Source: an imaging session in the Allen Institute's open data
# Two motor cortex cells switch on for seconds after one extra step of a water spout

A mouse earned 45 drops of water by way of a single neuron in its motor cortex, whose fluorescence drew a spout towards its mouth in small steps. On 26 occasions the spout stopped as soon as it reached the rewarded position. On the other 19 it took at least one more step and ended about 0.7 mm closer. The water valve opened for the same time either way.

Two other cells treated these as different events. After every one of the 19 overshoots, they switched on one after the other, typically for four to six seconds. After the ordinary rewards they mostly stayed quiet while the mouse drank. An average over all rewards would have described them as strong but unreliable reward cells. They were in fact highly reliable, and what they followed was a detail that was not part of the task's design.

The neuron meant to be in charge held a second surprise. It mostly fired after the spout had come close, and measurement noise did most of the work of bringing the spout there.

## The circuit and the task

The cells lay 125 µm deep in primary motor cortex, in upper layer 2/3, in a male mouse about six and a half months old. Excitatory neurons in this layer combine input from somatosensory cortex, thalamus and frontal cortex, and they excite one another and the output neurons of layer 5. Here they carried the calcium indicator GCaMP6s, which brightens when a cell fires. Activity is given as ΔF/F, where 1 means a doubling of resting brightness.

Twenty-three hand-picked cells were followed by two-photon microscopy at 19 frames per second, through six minutes of rest and 28 minutes of the task. Their delays after behavioural events could be up to 0.3 s shorter than given here. About half were quiet, with only occasional clear events. These serve as a gauge of the background glow from surrounding axons and dendrites, called neuropil, which is mixed into every cell's signal.

One cell, the conditioned neuron, controlled the spout. After a start tone, its fluorescence above a threshold triggered steps of 0.685 mm. Nine steps within ten seconds brought the spout to the mark, where a lick released water. The spout could keep stepping until that lick, which is how overshoots arose. It then stayed put until the next trial, which began only once the neuron was quiet. The mouse succeeded on 45 of 112 trials.

The threshold was adjusted three times in the first 40 trials. The rig also logged about 2.5 s of blue light, of unrecorded purpose, after every trial, starting 2.2 s after water or when time ran out.

In published work on this task, mice typically raise the conditioned neuron's activity and their success rate within tens of trials, while most neighbouring cells change little (Daie and colleagues, 2026, bioRxiv preprint). That did not happen in this session.

## 1. Two cells separate rewards by where the spout stopped

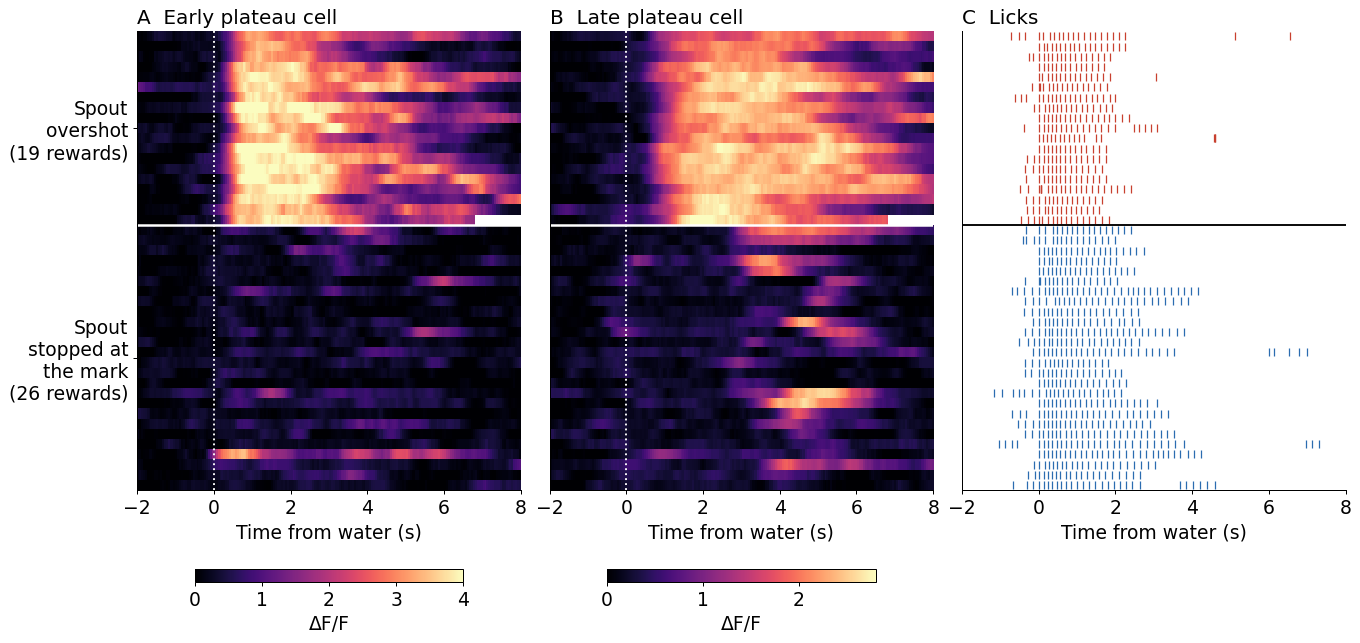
Each row of the figure is one reward. Two cells produced long, flat-topped responses, so I call them the early and late plateau cells. Between one and three seconds after water, the early cell averaged 3.5 ΔF/F on overshoot trials and 0.39 on the others. The late cell averaged 2.2 and 0.28.

In that window the two kinds of trial did not overlap at all. The early cell's weakest overshoot response was 2.9, and its strongest ordinary response was 1.4. For the late cell the values were 1.6 and 0.6. I found this split by inspection, but a perfect separation of 19 trials from 26 is far beyond chance (p < 0.000001 for each cell). Overshoots occurred from the first trial to the last, so slow drift cannot explain it. Both cells were almost silent during rest.

The mouse also behaved differently. Its run of licks ended a median of 1.8 s after water when the spout overshot, against 2.6 s otherwise (p < 0.0001). Licking itself looked much the same, with a median of 7.3 licks per second and contacts of about 55 ms in both cases. A short drink was not enough to recruit the cells: on the nine ordinary rewards with the briefest licking, both averaged only 0.31.

Movement of the brain is an unlikely cause. Sideways displacement after water was about half a micrometre in both kinds of trial. Depth estimates differed slightly, but when the brain was at its most displaced away from rewards, neither cell averaged more than about 0.2. Neuropil is also far too weak, since the quiet cells averaged 0.16 after overshoots and 0.13 otherwise.

On 17 overshoots the last step came within 60 ms before the rewarding lick, so the spout may have met the tongue while moving. Yet four ordinary rewards had the same timing and no plateau. The likeliest explanation is the closer position itself, where the spout or its drop may touch the face, or force a different posture of jaw and tongue. A contact that either happens or does not would turn a small difference in distance into an all-or-none input.

## 2. The response runs in a fixed order and outlasts drinking

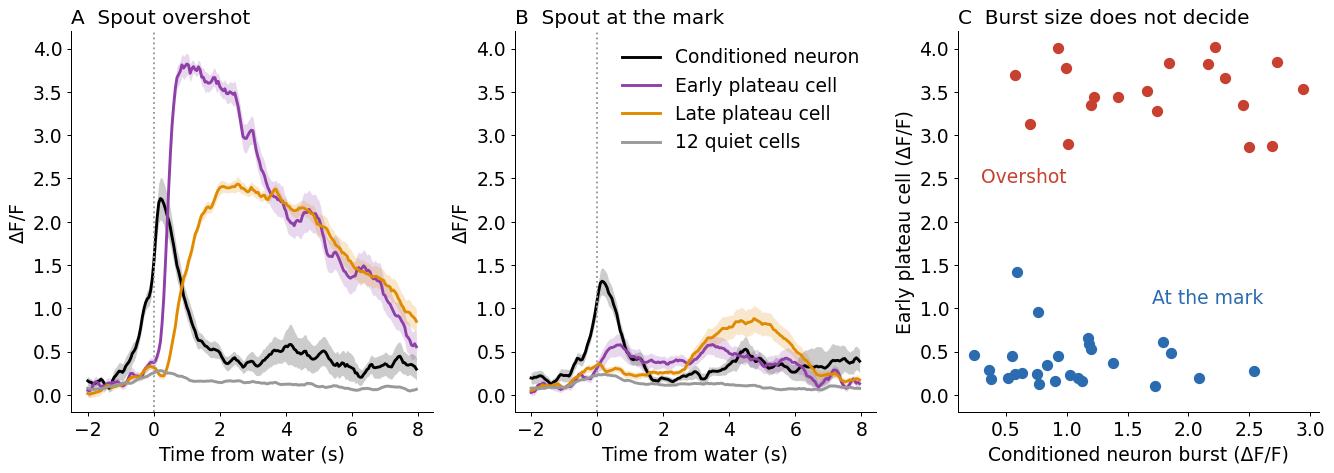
After an overshoot, the conditioned neuron peaked about 0.2 s after water. The early plateau cell reached half its height at a median of 0.43 s, and always between 0.28 and 0.53 s. The late cell followed at 0.88 s. It came second on all 19 trials, by a median of 0.45 s. Both were on well before the blue light.

The early cell spent a median of 4.2 s above half height (range about 2.5 to 6 s) and the late cell 5.7 s (about 3.5 to 8 s), well past the end of drinking. The conditioned neuron's signal, carried by the same indicator, faded in about a second, so the plateaus probably reflect continued firing. Their size varied by only 10% from trial to trial, against 41% for the conditioned neuron's bursts. Saturation of the indicator could contribute to that constancy.

Overshoots were not assigned at random. A large burst in the conditioned neuron made an extra step more likely, so the burst itself might have ignited the pair. The trials argue against this (panel C). On the eight overshoots with the weakest bursts, averaging 1.0, the early cell still reached 3.5. On the eight ordinary rewards with the strongest bursts, averaging 1.7, it reached only 0.39. Within either kind of trial, burst size was unrelated to either cell's response (rank correlations between −0.08 and 0.15).

Several observations show that the cells are not simple detectors of spout position. On two trials the overshot spout stayed in place for more than 16 s, and both cells subsided and then fired again without it moving. The early cell also fired strongly, though more briefly, on one ordinary reward and on one trial where the spout reached the mark just too late to give water. Finally, the late cell responded on 18 of the 26 ordinary rewards, but seconds later than after an overshoot, a median of 0.65 s after the last lick. Its onset tracked the end of licking (rank correlation about 0.8) rather than the blue light.

My guess is that the pair belongs to an action, such as wiping the mouth or bringing a paw to the face. The closer spout would provoke it at once, while a version of it would often follow an ordinary drink. Other work shows that mouse motor cortex encodes the direction of licks (Mayrhofer and colleagues, 2019, Neuron) and is engaged when the hands bring food to the mouth (Barrett and colleagues, 2026, bioRxiv preprint). No video was available to me, so the action remains unidentified. The half-second lag between the cells suits successive phases of a movement better than one cell directly driving the other.

## 3. The conditioned neuron mostly fired once the spout had arrived

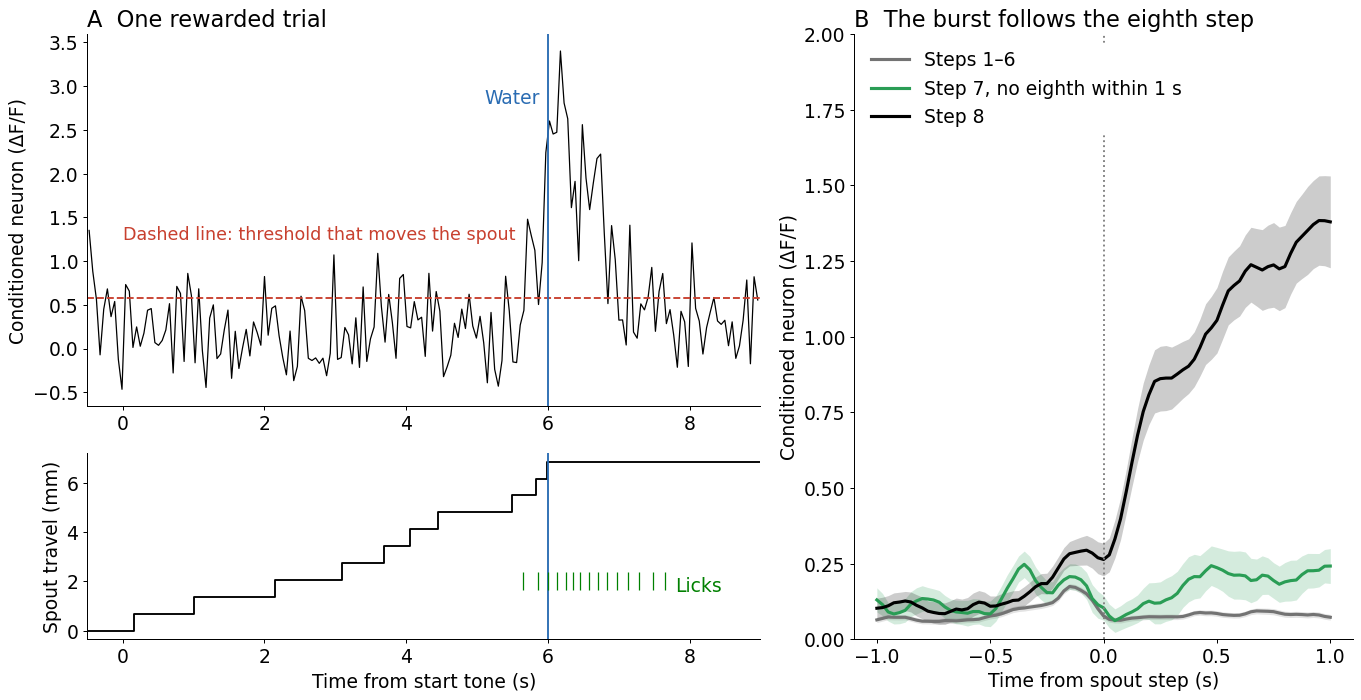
The conditioned neuron was dim, and its threshold sat only about 1.7 standard deviations of noise above its quiet level. Between bursts, 6.4% of frames crossed the threshold, close to the 5.1% expected from frame-to-frame noise alone. These fluctuations had almost no memory from one frame to the next (correlation 0.05), unlike calcium signals, which last many frames.

They nevertheless moved the spout. Of the 690 steps that were among the first seven of a trial, 91% occurred outside any burst, meaning a half-second average above 0.6 ΔF/F. On 30 of the 45 successful trials, the cell did not burst at all before the seventh step. Isolated spikes hidden in the noise may have helped, but the approach was largely a random creep of about 0.7 steps per second.

That changed at the eighth step (panel B). When the cell was not already bursting, a burst followed within a second of only 2% of the first five steps, but of 93% of eighth steps. The seventh step did little by itself: when no eighth came within that second, a burst followed on 4 of 25 occasions. The eighth step also brought the spout within reach of the tongue, and the first lick landed a median of 0.18 s later. From that position the spout advanced at 2.4 steps per second, more than three times its earlier rate.

Because the cell moves the spout, some link between the two is guaranteed. Failed trials help to separate cause from effect, since the spout freezes when time runs out. On seven failures it froze at the eighth or ninth step, and the mouse licked the dry spout. The conditioned neuron averaged 1.0 ΔF/F over the next two seconds, against 0.10 on the other 60 failures (p < 0.0001). It therefore fired near the spout even when firing moved nothing and no water came.

Two other cells joined in around the time of reward, each rising by about 0.6, compared with 1.2 for the conditioned neuron and 0.17 for the quiet cells. The start tone raised no cell by more than 0.07.

The probable mechanism is a feedback loop that passes through the animal. Noise brings the spout close, the mouse senses it and reacts, and the accompanying sensory or motor input excites the conditioned neuron. Its burst then supplies the last step, and sometimes one too many. In the published task, a pole on the spout lets the whiskers sense its approach. Licking alone fits poorly, since the cell faded while the mouse was still drinking and often burst again with the spout close but unlicked. Touch, other movements and the expectation of water cannot be told apart here.

## 4. Rewarded bursts did not grow

The mouse earned 10, 12, 12 and 11 rewards in the four successive quarters of the session, each of 28 trials. Success had no trend, including over the last 73 trials, when the threshold was left unchanged. The conditioned neuron's average activity during trials was equally flat (rank correlation with trial number −0.01).

If anything its burst at reward shrank, from 1.8 ΔF/F over the first 15 rewards to 1.1 over the last 15 (p = 0.03 for the trend), though the decline was not reliable once the threshold was fixed (p = 0.2). A general loss of signal is unlikely, because both plateau cells responded slightly more strongly as the session went on. The mouse also stayed engaged, collecting water every time the spout reached the mark in time.

A burst coincided with reward dozens of times, yet the cell did not become more active. One possible reason is that the early part of each trial offered little to learn from. The spout advanced without any clear firing, and reward came on 40% of trials anyway. Reinforcement may simply have maintained a strategy of waiting and licking. One session without learning cannot test that idea.

## 5. Three waiting cells fall silent into the next trial

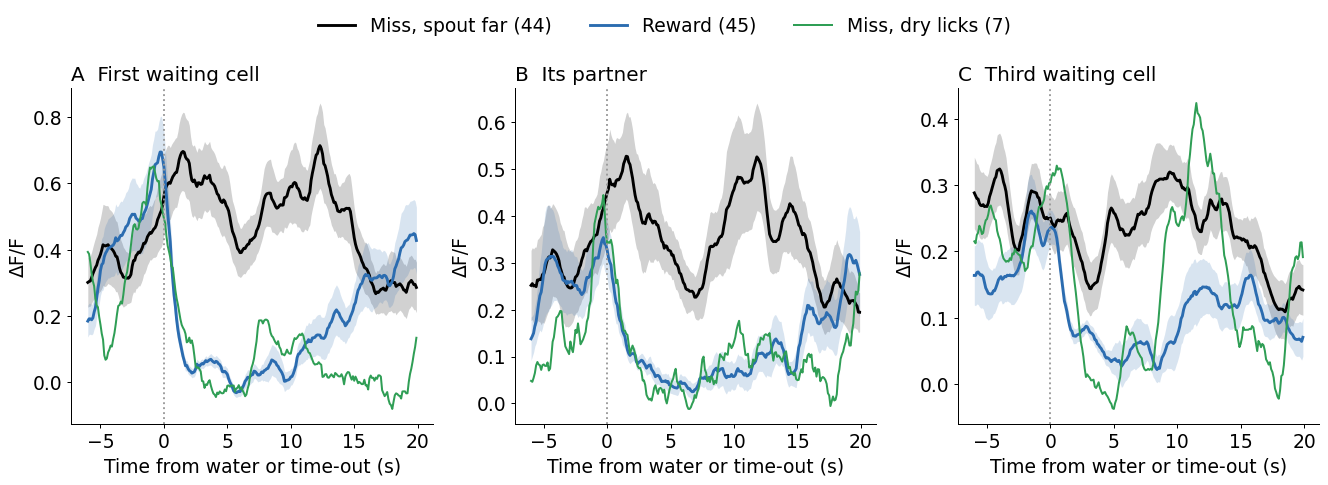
Three cells fired in irregular bouts while the spout was out of reach and stopped when the mouse drank. The most active one more than doubled its signal between the first step and the eighth. From the seconds before water to the period two to seven seconds after it, their activity fell from 0.41 to 0.03, from 0.26 to 0.06, and from 0.18 to 0.06. Each fall exceeded those found at randomly shifted times (p < 0.005). The quiet cells brightened slightly on average in the same period, so dimming neuropil was not responsible. Overshoots and ordinary rewards silenced the three about equally, whereas failures with the spout far away, followed by the same blue light, did not.

Two of them needed about 15 s to recover, whereas the next trial began about 7 s after water. They therefore carried a trace of the previous trial. In the first four seconds of a new trial, the most active one averaged 0.05 after a success and 0.39 after a failure.

This resembles a memory of reward, but water was not needed. After the seven failures with dry licks, that cell dropped to 0.01, compared with 0.59 when the spout had stopped far away (p < 0.001). It remained low, at 0.09, at the start of the next trial. The other two cells dropped in the same way, with weaker evidence (p = 0.03 and 0.05). Those two also quietened when the spout stalled at the seventh step and the tongue never touched it, while the most active one kept firing.

The waiting cells thus seem to mark a state that ends when the mouse engages with the spout. Local inhibition recruited by licking could begin the silence. Its length suggests something slower as well, such as a change of posture or arousal that removes their drive. The silence had no evident cost, since the mouse succeeded on 36% of trials after a success and 42% after a failure.

## 6. Small groups act together, and one cell can be enough

Most cells shared little. The median correlation between pairs, measured in half-second intervals, was 0.13 during the task and 0.06 at rest, and most of that was background shared with the quiet cells. The strongest common pattern accounted for only 19% of the variation during the task.

Two pairs came together only with the task. The plateau cells correlated at 0.82 during it and 0.13 at rest. The conditioned neuron and one of its companions at reward correlated at 0.53 and −0.01. Shared input tied to the spout could explain both, although cells that hardly fire at rest could conceal a connection.

Two of the waiting cells were different. They correlated at 0.62 in the task, 0.60 away from rewards and 0.50 at rest, while time-shifted comparisons away from rewards never exceeded 0.15. The third waiting cell was nearly independent of them, despite falling silent at the same moments. The coupling was lopsided: 93% of the less active partner's large events came with an event in the other, but only 50% the other way round. They may be two cells with strong common input and different thresholds. They could also be two parts of one neuron, which these signals cannot exclude.

Either plateau cell alone identified an overshoot on 100% of held-out trials, with 50% expected from guessing. Among the other 21 cells, one chosen at random averaged 56%, four 72%, eight 79% and all together 92%. Even the 12 quiet cells reached 91%, which suggests a faint change across the surrounding tissue, from unrecorded cells or slight movement. Between two seconds and half a second before water, all 23 cells together managed only 53%. Accuracy rose to 76% in the last half second, as the final steps were being taken, but there was no earlier sign that the circuit was set for one outcome or the other.

## What this session adds

In this one mouse, most of the active cells were organised around the encounter with the spout. Some fired while it was out of reach, some as it arrived, and two when it came a fraction of a millimetre closer than usual. The cells were few and hand-picked, so their proportions say little about the layer as a whole.

Three signals here invited an abstract reading: a burst that commands the spout, a response to reward, and a memory of success. Each turned out to follow how close the spout came, and probably what the mouse did about it. Placing the spout at the two final positions at random, while filming the face and paws, would test whether position causes the plateaus, and whether the cells report a touch or take part in a movement.

